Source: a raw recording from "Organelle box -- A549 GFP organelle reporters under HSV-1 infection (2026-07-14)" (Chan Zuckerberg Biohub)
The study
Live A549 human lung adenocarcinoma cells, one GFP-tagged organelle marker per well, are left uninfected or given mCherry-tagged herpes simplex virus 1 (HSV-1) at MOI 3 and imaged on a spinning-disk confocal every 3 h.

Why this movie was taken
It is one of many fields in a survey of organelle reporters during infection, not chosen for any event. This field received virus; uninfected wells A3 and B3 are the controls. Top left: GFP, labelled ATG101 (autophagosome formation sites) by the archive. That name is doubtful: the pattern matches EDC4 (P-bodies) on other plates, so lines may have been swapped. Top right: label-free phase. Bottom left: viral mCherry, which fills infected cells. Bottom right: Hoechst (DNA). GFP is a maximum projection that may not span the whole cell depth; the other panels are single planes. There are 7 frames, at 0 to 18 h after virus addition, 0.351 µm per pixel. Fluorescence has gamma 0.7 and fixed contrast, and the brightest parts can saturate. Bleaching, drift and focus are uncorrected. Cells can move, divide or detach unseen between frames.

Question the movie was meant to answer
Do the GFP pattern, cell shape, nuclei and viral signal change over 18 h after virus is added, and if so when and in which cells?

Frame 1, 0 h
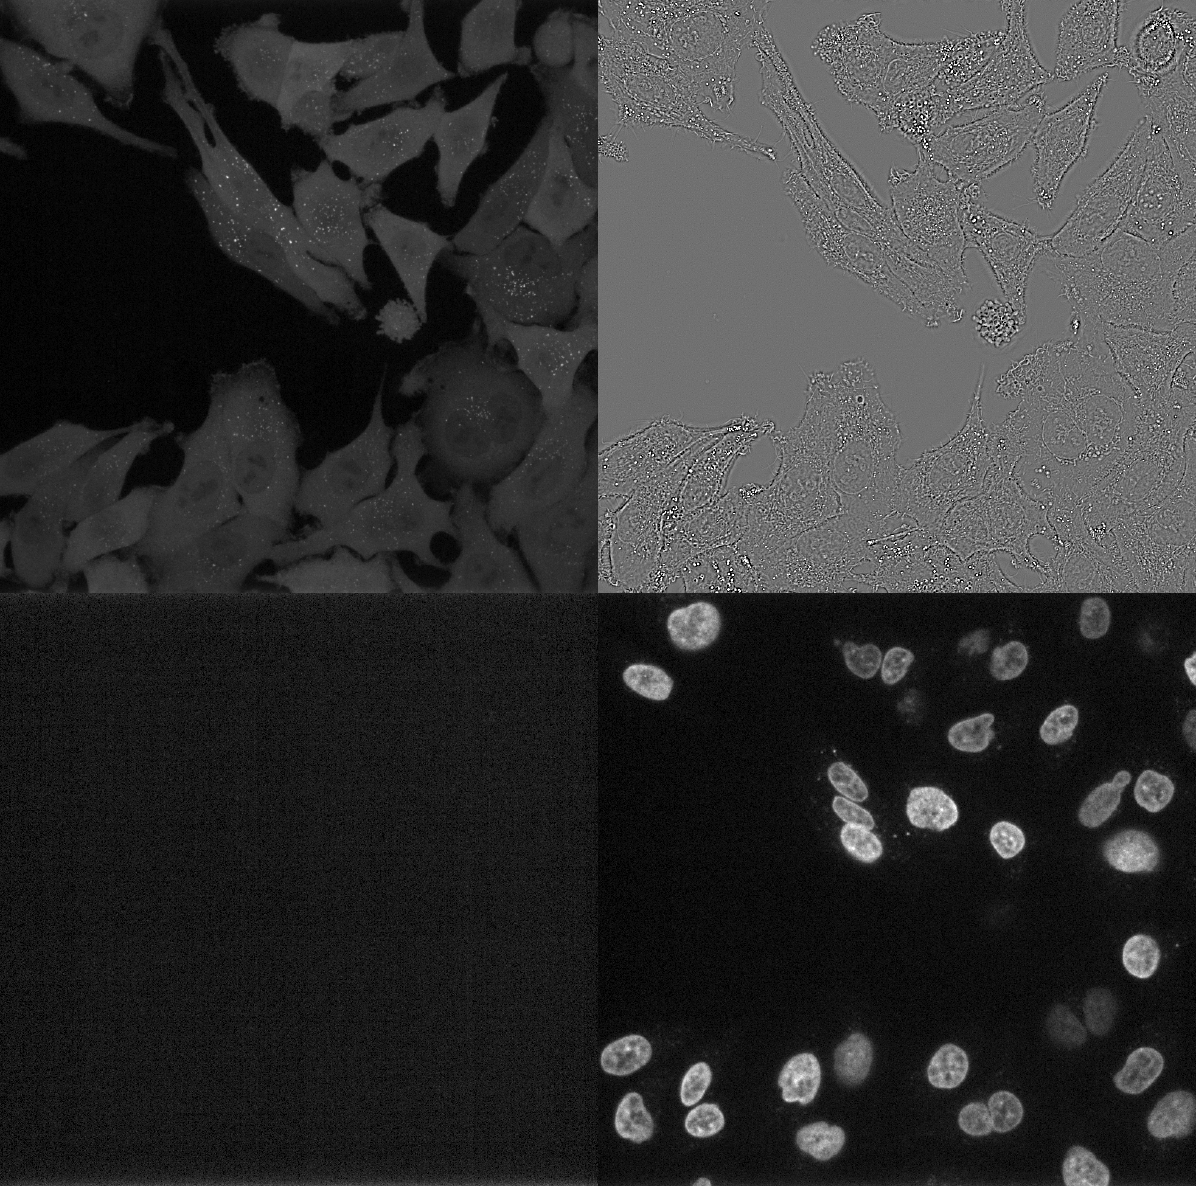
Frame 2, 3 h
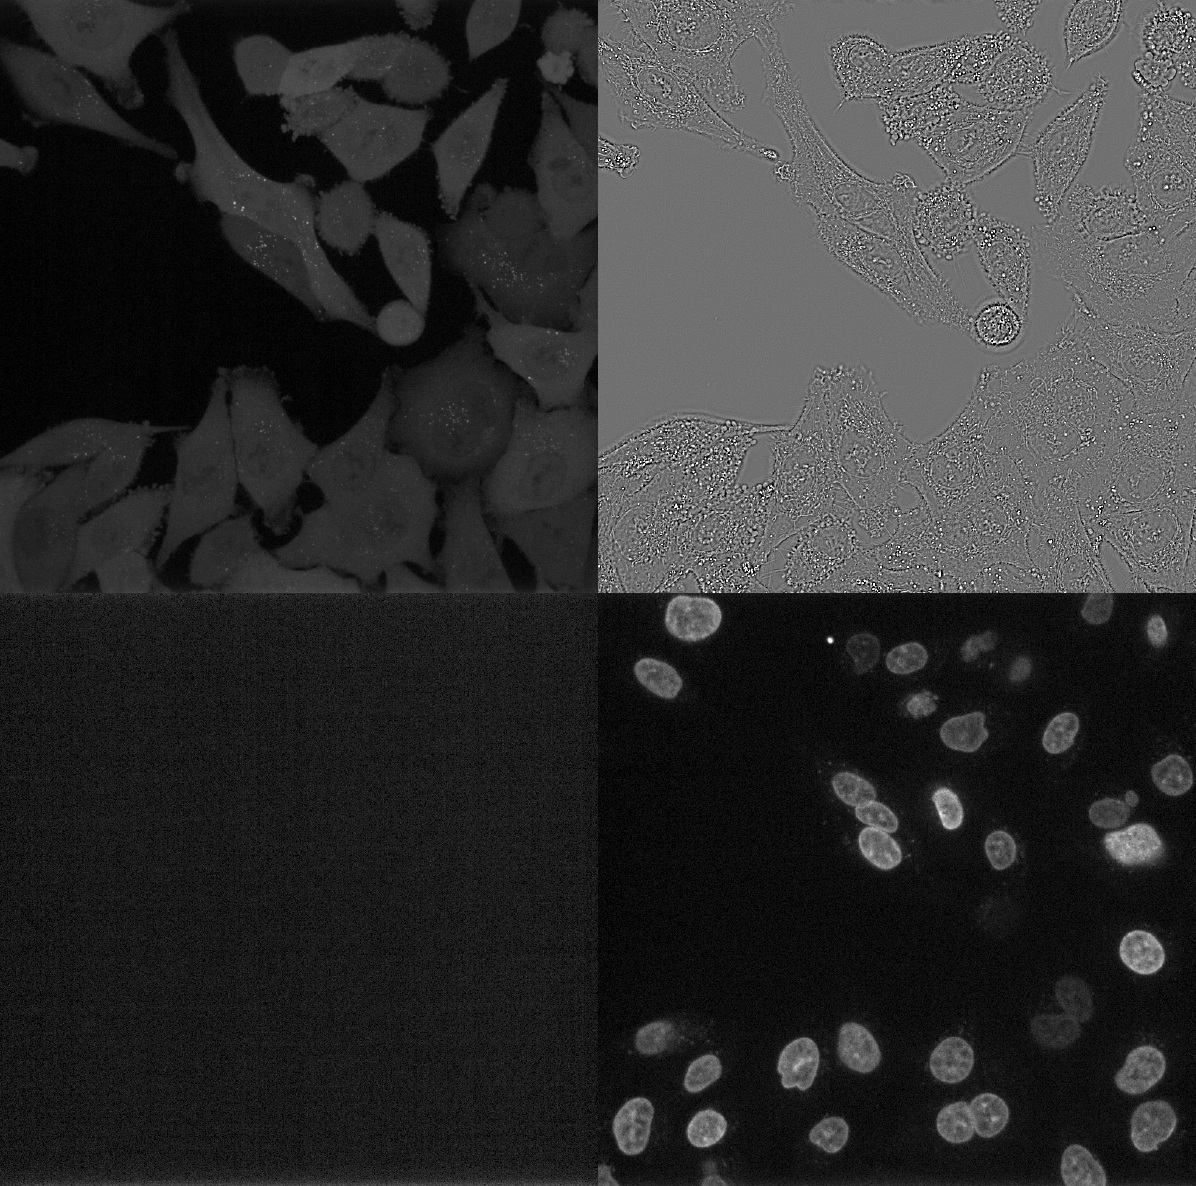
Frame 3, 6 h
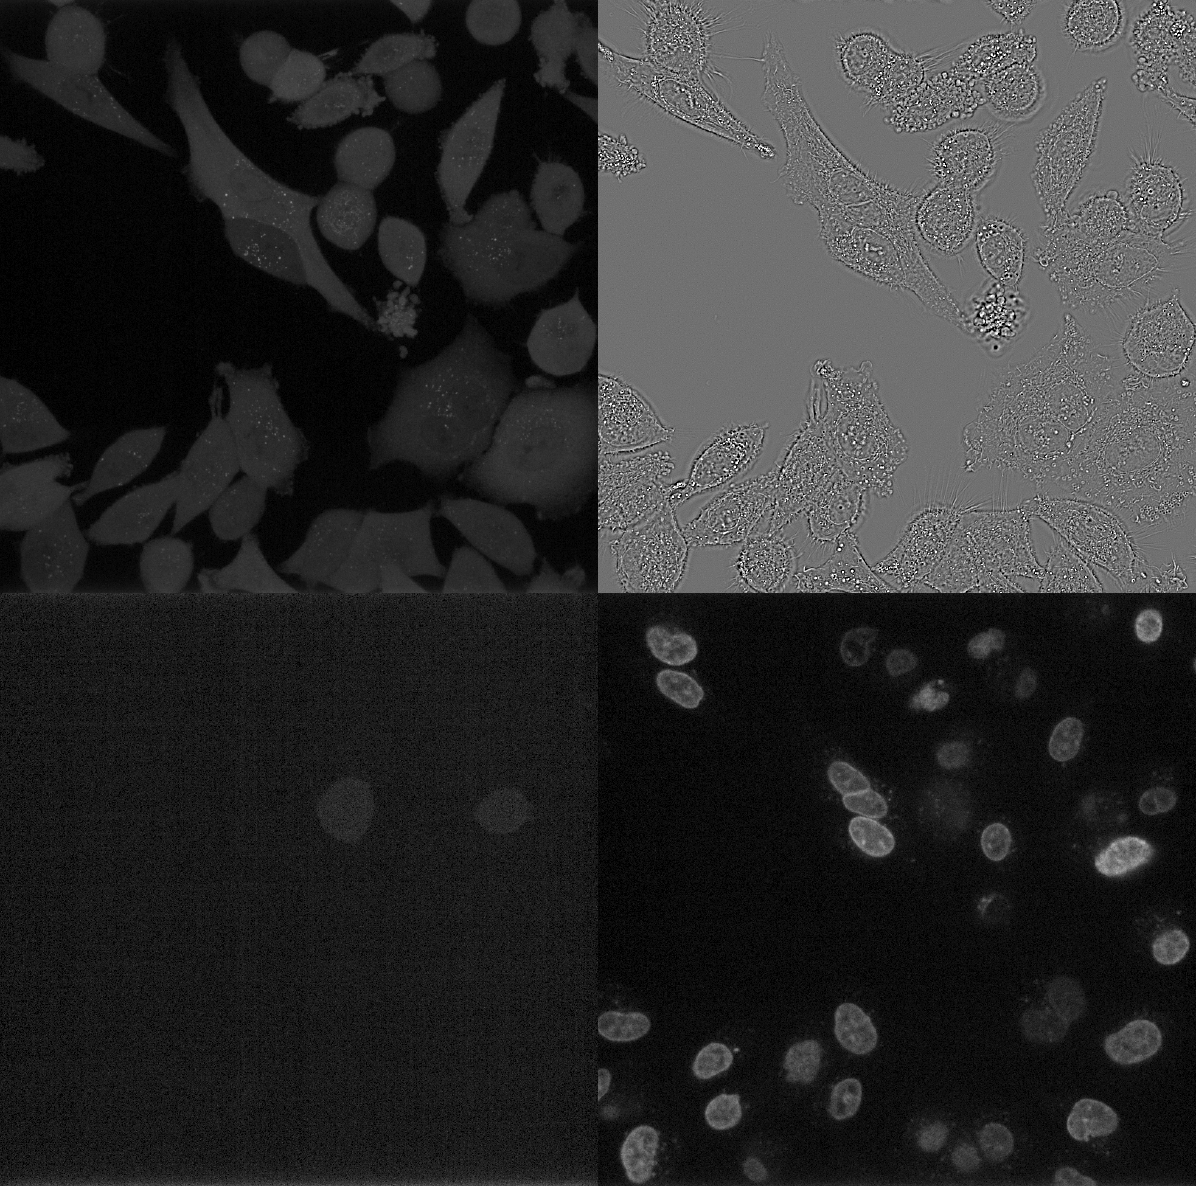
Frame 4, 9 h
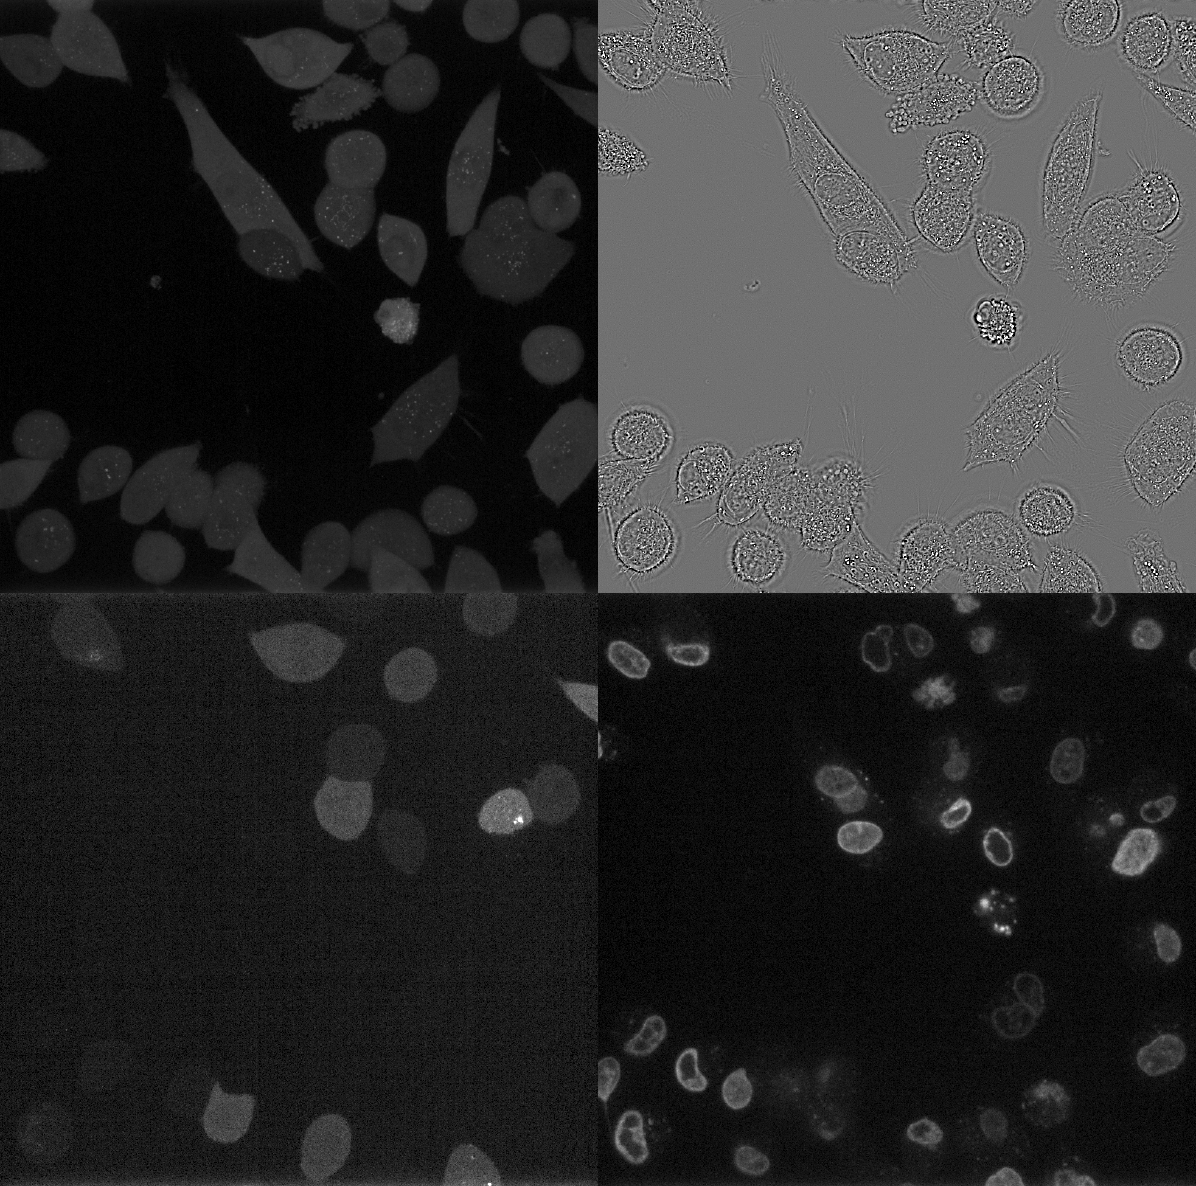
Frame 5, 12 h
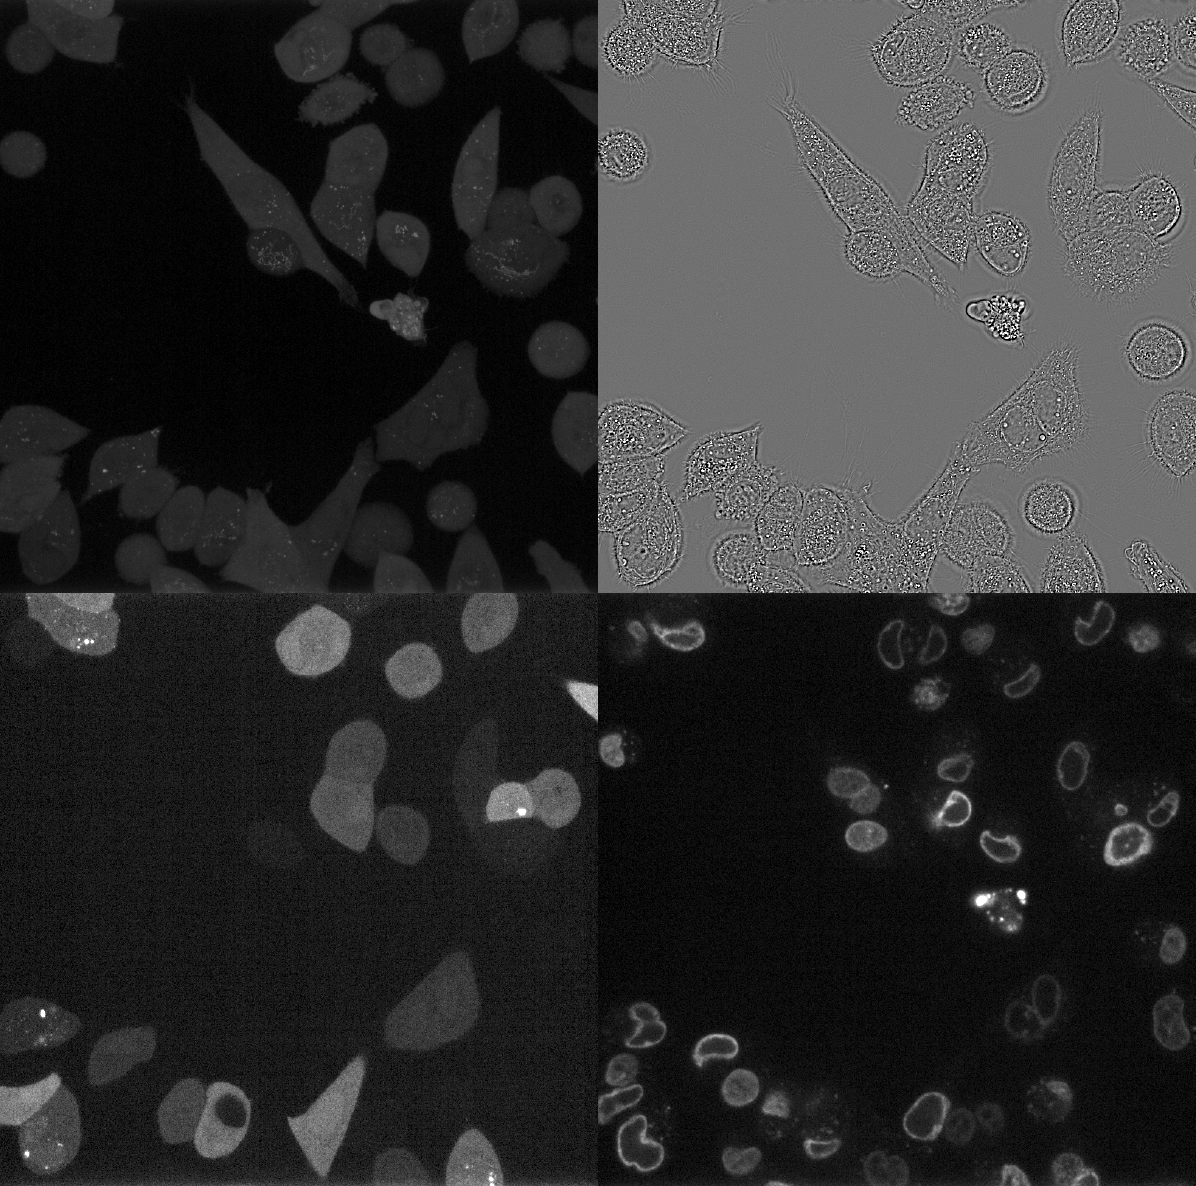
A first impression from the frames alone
The sheet contracts before viral mCherry is detectable, including in cells that stay negative. Seen: measured cover falls from 59% at 3 h to 44% at 6 h and 33% at 9 h, while only two cells are mCherry-positive at 6 h. Uninfected fields keep spreading. The long cell retracts without ever becoming detectably positive. Inference: entry, early viral proteins or host shutoff could act before the reporter, or a soluble component of the inoculum or paracrine signal could act on every cell. The last option would make contraction a response to exposure rather than to productive infection.

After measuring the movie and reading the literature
Cells shrink before the virus marker appears
In wells given herpes virus, 32 of 43 tracked lung cells that later showed the virus's red marker had already shrunk at 6 hours, before it could be seen, against 1 of 33 cells in wells without virus; whether cells that never become infected also shrink was not settled.

What cannot be tested comes first: no mock inoculum is recorded, and there is no inactivated virus and no immediate-early stain. The timing is measured; the cause is inferred.

The observation holds. Cover in the main field falls from 58.9% at 3 h to 44.6% at 6 h and 33.6% at 9 h; three thresholds and Otsu agree. Rounding is obvious in GFP and phase, nuclei persist, and GFP area per nucleus nearly halves. At 6 h only two cells show mCherry. Three further infected fields repeat the fall and two uninfected fields keep spreading.

Cell by cell, of 43 tracked cells in four infected fields that first became detectable at 9 h or later, 32 were already more than 10% smaller at 6 h; 11 were not. In controls it was 1 of 33. Only about a third of nuclei gave usable tracks. The difference begins earlier: from 0 to 3 h control cells enlarge 1.13-1.21-fold, infected ones 0.89-1.04-fold.

'Cells that stay negative' is the weak part. The long cell, the only living one tracked here, does not shrink from 3 to 6 h; it retracts afterwards, 1062 to 766 to 549 um2 at 6, 9 and 18 h, with mCherry at background. Over four fields there are 13 such cells: 6 are smaller at 6 h, 7 at 9 h, 11 at 12 h, against 1, 2 and 3 of 33 controls. Seven of the 13 were filmed only to 15 h, a few brighten slightly at the end, and mCherry is a single plane, so they may be slow or faint infections.

The simplest reading is ordinary rounding in cells already infected, with a lagging reporter, about 70%. About 91% of GFP area here is positive by 18 h (inflated by glare), one cell shows rim-like nuclei before visible mCherry, and published immediate-early ICP0 appears at 2-3 h. Against it: earlier reporter onset does not mean stronger contraction, the automated nuclear index gave no support, and the nearest paper usually places rounding with its late reporter. A well-wide cue, abortive infection or virion entry remain open. Cells are not independent, with two wells per condition.

Maximum projection should not invent shrinkage, since phase agrees; it is the negative label that the single mCherry plane could distort. HSV-1 rounding is classical. What is left is a modest timing count ahead of this reporter.

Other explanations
1. Virion entry, tegument effect, abortive or slow infection in the 13 never-detected cells (about 50% for them). For: MOI 3 exposes nearly every cell; they contract less than late-onset cells at 9 h (0.83 v 0.60, p=0.03, with the three dying cells included). Against or weak: the difference is not significant at 6 h (p=0.24) or against early-onset cells at 9 h (p=0.13). Several drift upward at the last frames (up to 3.7 at 18 h, 2.5 at 15 h, cut-off 4), so some may be slow positives.

2. Soluble inoculum component, medium handling or paracrine cue acting on every cell (about 20% as main cause, about 30% as a contributor). For: spreading is stalled by 3 h; contraction is nearly independent of onset. Against: 7 of 13 never-detected cells had not shrunk at 6 h. The record does not say controls got a mock inoculum.

3. Mechanical release when neighbours round (about 15% for the 13). Controls spread into free space, but contact loss was not tested.

4. Artefact (under 5% for the cover fall). Thresholds, phase, nuclei counts and identically imaged controls argue against fading, focus and light damage. Maximum projection: a rounded cell projects its widest outline, so projection should not invent shrinkage, and a thin edge missed by the stack is unlikely since single-plane phase agrees. For the 'negative' label, artefact is a real possibility: mCherry is one plane, 8-bit and gamma-scaled, so faint or out-of-plane signal can be missed. Well position is confounded with virus.

5. Dying cells: 3 of 16 tracks, removed before a check.

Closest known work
Nearest: PMC7948757 (opened, passages): dual-reporter HSV-1 in fibroblasts, mostly MOI 3. Same: rounding, protrusions, indented nuclei, asynchronous progress; immediate-early ICP0 visible at 2-3 h, before late gC-mCherry. Differs: rounding usually placed at stage 3, with the late reporter; no area time course or reporter-negative contraction in the passages read. What is left as new here is only a count: 32 of 43 cells smaller at 6 h before this (unspecified) reporter is detectable.

PMC10317221 (opened, passages): calls rounding the classical CPE and ties it to late protein synthesis; VP22-null virus spreads without CPE. No early single-cell shape data in the passages read.

PMC10385634 (opened, passages): ICP4, Rap1b and CDC42/RAC1 linked to cytoskeletal rearrangement in corneal cells. No reporter-negative contraction in the passages read.

PMC2832691 (opened, passages): entry-defective virions signal by binding alone (NF-kB peak 2-3 h). A precedent for a pre-expression effect, on transcription, not shape.

PMC7326776 (opened, passages): ICP4-YFP peaks at about 8 h; kinetics only.

PMC7097924 (opened, passages): ICP4-YFP-negative cells treated as aborted infections; no shape data found.

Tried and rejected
Automated Hoechst rim/centre index as an independent infection sign: few nuclei above 1.3 even at 18 h when rims are obvious by eye, and only 1 of 97 mCherry-negative nuclei above 1.3 at 9 h, which was the dying cell; it lacks sensitivity, so it neither supports nor refutes early infection. Connected-component area of the long cell at 0-6 h: merges with neighbours. mCherry counts per nucleus at 0-3 h: edge glare gave false positives in all wells, so edge cells were dropped. Earlier reporter onset with stronger contraction: not found. Three of 16 never-positive tracks were dying cells, removed. mCherry cut-off 2.5 or 6 instead of 4: 9 h ratio stays 0.83 with the dying cells included. Not tested: effect of lost neighbour contact, mock or inactivated virus.

